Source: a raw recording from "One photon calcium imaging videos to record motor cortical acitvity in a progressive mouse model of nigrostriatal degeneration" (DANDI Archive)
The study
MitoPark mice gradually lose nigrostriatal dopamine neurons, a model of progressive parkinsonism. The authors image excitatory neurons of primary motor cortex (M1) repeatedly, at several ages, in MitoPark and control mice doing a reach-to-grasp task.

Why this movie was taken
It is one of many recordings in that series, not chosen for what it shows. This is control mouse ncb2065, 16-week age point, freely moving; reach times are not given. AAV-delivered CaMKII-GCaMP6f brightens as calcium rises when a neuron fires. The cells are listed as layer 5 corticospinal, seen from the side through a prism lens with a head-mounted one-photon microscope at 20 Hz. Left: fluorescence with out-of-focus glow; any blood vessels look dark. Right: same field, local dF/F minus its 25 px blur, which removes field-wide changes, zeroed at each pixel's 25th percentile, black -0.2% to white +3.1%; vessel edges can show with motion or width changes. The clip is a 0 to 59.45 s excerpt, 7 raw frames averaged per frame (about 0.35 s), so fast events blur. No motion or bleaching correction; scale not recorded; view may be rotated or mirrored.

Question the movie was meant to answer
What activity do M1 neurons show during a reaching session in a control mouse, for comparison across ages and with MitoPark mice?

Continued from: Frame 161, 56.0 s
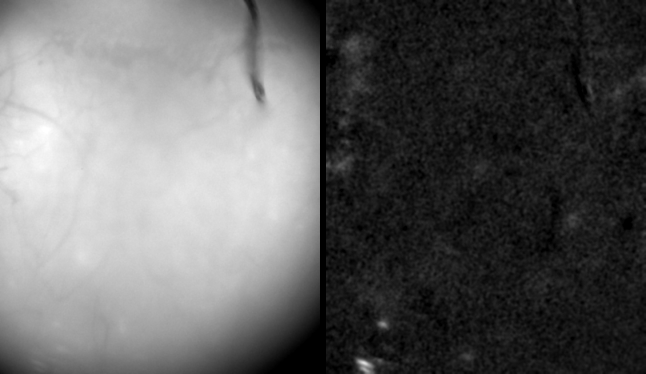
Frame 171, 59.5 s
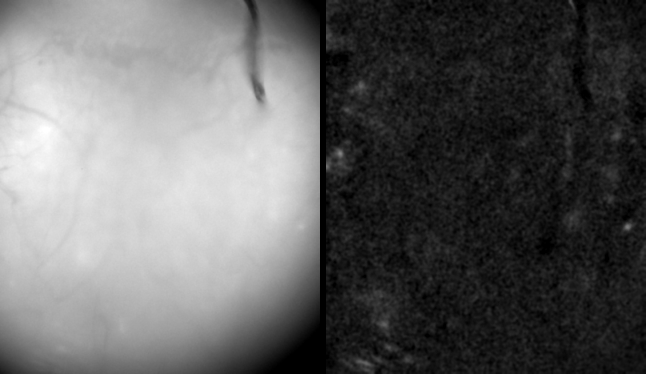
One or more neurons above the fine vessels fire a strong burst, then activity passes to a compact cell below. The upper signal, lost in haze at 56.0 s, reaches the display limit by 56.7 s, stays there at 57.0 s and falls to about half by 57.7 s. That drop is close to GCaMP6f clearance, though a faint tail lasts to 59.5 s, perhaps from a few later spikes. It peaks between the earlier dominant cell and the adjacent one that burst near 43.7 s, and is elongated along the line joining them, so both may have fired together, or a third cell between them; a proximal dendrite could also lengthen it. The lower cell appears by 58.4 s, peaks at 58.8 s and is weak by 59.5 s, another short bout from the compact neuron that fired repeatedly from 49 s.

Beyond the large vessel, a compact neuron builds from about 57.0 s to 58.4 s and remains active; it sits where the brightest cell of 0.0 s was, so it is probably that cell again. A softer source nearby, active around 36 to 42 s, rises weakly, while the central tissue stays quiet. The long-active border group winds down, and its small neighbour peaks at 56.3 s and fades by 57.7 s.

Throughout this minute, this control mouse's M1 shows sparse, staggered firing with repeated recruitment; its link to reaching remains unknown.

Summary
Excitatory neurons in M1 integrate cortical and thalamic input and send spikes to their targets, here listed as the spinal cord. Each burst admits calcium, which brightens GCaMP6f until the cell clears it. Over this minute, small and changing sets of neurons fired while most of the field showed no distinct active cell. A compact cell beyond the large vessel and one at the lower border led at 0.0 s, and an upper edge cell from about 0.7 to 3 s. One neuron above the fine vessels then dominated from 7.3 to about 12 s and again from 14.0 to 17 s. Activity passed to a group beyond the large vessel (19 to 22 s) and then through several different neurons among the fine vessels (23 to 28 s). The once-dominant neuron fired again near 33 s, but the burst at 43.5 s came from an adjacent cell, and that at 57 s from one or both of these or a cell between them. The upper edge cell led again near 25 and 39 s, a pair beyond the vessel at 42 to 44 s, and a lower-border group from 47 to 56 s. By 59.5 s activity was weak. Active periods lasted from about a second to several seconds.

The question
The movie answers this partly. It shows clearly that M1 activity in this control mouse was sparse, staggered and recurrent, with no sustained burst across the visible population: no more than about eight of roughly a hundred candidate sources stood above about 1% at once. The frames at 15.7, 26.9 and 42.0 s show different but overlapping active sets. The cell above the fine vessels is shared by the first two, the upper edge cell by the last two, and a cell beyond the large vessel by the first and last. Neighbours followed separate time courses (19 to 22 s, 30 to 33 s, 42 to 44 s). The processing removed field-wide changes. Raw fluorescence varied by only about 1% overall, but a modest shared rise could be hidden in that. Without reach times, no activity can be assigned to reaching, and one minute from one mouse cannot show effects of age or dopamine loss.

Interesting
1. The same neurons were recruited repeatedly, with different outputs each time. The neuron above the fine vessels rose for about 3 s to near 6.6% from 7.3 s, but peaked within a second and lower at 14.4 and 33 s. A compact cell among the fine vessels fired five short bouts between 49 and 59 s. Output may vary with behaviour or input strength. I am fairly sure of these identities, because the vessels moved by far less than a soma width. Source extraction aligned to behaviour video would test the link.

2. Adjacent neurons did not fire as one. Of the pair beyond the large vessel, one peaked near 41.5 s and the other near 43.4 s, and the two neighbours above the fine vessels led separately at 33 and 43.7 s. Neighbours may share some input but differ in other drive or excitability. I am moderately sure, since one-photon glow mixes signals. Two-photon imaging and pairwise correlations over many bouts would help.

3. At least three soft sources in the central tissue rose at separate places: one from 10 to 19 s, one from 37 to 44 s, and one from 34 to 39 s and again from 49 to 54 s. They could be different out-of-focus neurons or active dendrites, so the central tissue may be less quiet than it looks. I am unsure of their identity. Refocusing through depth, or sparse labelling, would show whether somata lie there.

